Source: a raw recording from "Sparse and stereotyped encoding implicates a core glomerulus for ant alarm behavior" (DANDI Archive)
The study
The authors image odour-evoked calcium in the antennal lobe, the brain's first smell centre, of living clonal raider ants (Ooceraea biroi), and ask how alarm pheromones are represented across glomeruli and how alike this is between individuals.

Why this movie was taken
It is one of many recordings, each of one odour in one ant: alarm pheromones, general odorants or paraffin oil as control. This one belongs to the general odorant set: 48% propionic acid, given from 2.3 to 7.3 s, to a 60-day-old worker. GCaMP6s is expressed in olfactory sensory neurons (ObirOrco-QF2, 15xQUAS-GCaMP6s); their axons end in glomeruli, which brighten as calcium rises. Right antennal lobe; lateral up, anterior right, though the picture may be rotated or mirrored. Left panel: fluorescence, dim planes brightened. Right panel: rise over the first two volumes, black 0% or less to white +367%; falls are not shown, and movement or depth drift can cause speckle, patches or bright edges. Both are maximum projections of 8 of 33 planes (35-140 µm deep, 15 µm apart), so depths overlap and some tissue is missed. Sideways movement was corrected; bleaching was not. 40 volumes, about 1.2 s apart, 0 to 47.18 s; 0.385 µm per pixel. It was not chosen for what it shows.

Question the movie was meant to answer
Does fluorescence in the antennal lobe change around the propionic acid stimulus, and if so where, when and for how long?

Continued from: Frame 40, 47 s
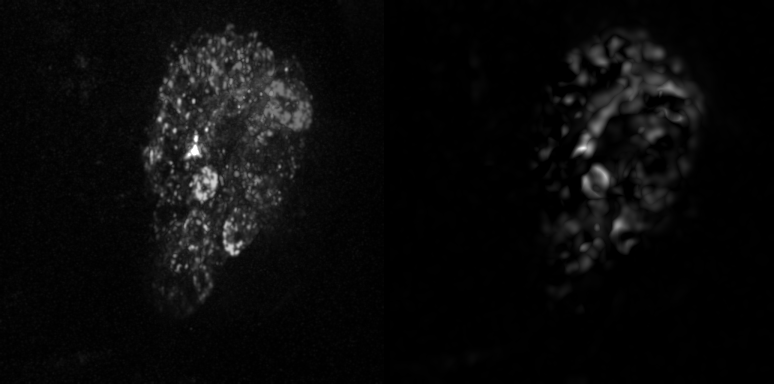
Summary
Olfactory sensory neurons expressing Orco send axons into glomeruli of the antennal lobe, where odour-driven firing should raise terminal calcium and brighten GCaMP6s. Here the changes followed tissue position and depth. Before the odour, many glomeruli were already visible through baseline GCaMP6s. From about 4 s, a glomerulus medial to the bright clump brightened; its rise passed 150% by 8 s and, with dips, climbed to about 230% at 25 s, when the lobe least resembled its first volume. It then fell in steps, vanished at 35 s, returned at 36 s, vanished at 38 s, returned at 39 s, vanished at 40 s and returned from 41 s. Its coarse ring of terminals came and went within single volumes as other glomeruli changed outline, and it was absent whenever the lobe again matched its starting appearance closely, which fits tissue entering and leaving sampled planes better than calcium. Separately, the clump and its beads jumped about 9 µm between the same two positions throughout, including at 6, 12, 36, 42 and 47 s, bringing the streak and full curved lateral band with them while glomeruli elsewhere usually moved little. I first read the glomerulus as a likely response; its later behaviour made that doubtful.

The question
The movie answers the question only partly. Fluorescence changes around the stimulus, mainly in the glomerulus medial to the clump from about 4 s and along the lateral band. However, the band recurs at 13 and 47 s with the clump's lateral position, without odour. The glomerulus is bright at 13, 31, 39 and 47 s but absent at 35, 38 and 40 s, so its duration does not measure calcium, and it shows no distinct peak at odour offset. In the same ant given paraffin oil alone, tissue at the same site beside the clump rose to between 180 and 260% in many volumes after 32 s, again switching within single volumes as the depth changed, so no odour is needed. By contrast, in another ant given the same acid, an anterior-lateral glomerulus began to brighten at about 7 s, stayed near its 170% maximum from about 13 to 21 s and faded smoothly to about 55% by 47 s. No broad or lasting response of that kind can be assigned to propionic acid here. A brief response in the candidate remains possible, as do weak responses hidden by movement or in unsampled tissue, and falls are not shown.

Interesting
1. The clump's plane flips between two nearly fixed positions while most neighbouring glomeruli stay within about a micrometre. An alignment step locking onto different tissue as depth drifts is more likely than the brain stretching. I am confident of the two positions, less of the cause; the unaligned planes, or a second calcium-independent label, would test it.

2. Several glomeruli, including the candidate at 39 and 47 s, appear as rings of labelled terminals around dimmer centres. Orco-positive axons may occupy an outer shell, as sensory axons do in honeybee glomeruli (PMC4148592), leaving the core to other neurites. I am moderately sure of the rings, less of the explanation. Synaptic and projection-neuron staining in fine-step stacks would test it.

3. The bright clump persists, and a beaded fibre runs from near it toward the anterior-lateral lobe from the first volumes on. It could be an axon bundle, strongly expressing terminals or damaged, calcium-loaded axons. Confidence is low; tracing through all 33 planes, a calcium-independent label and comparison across ants would help.

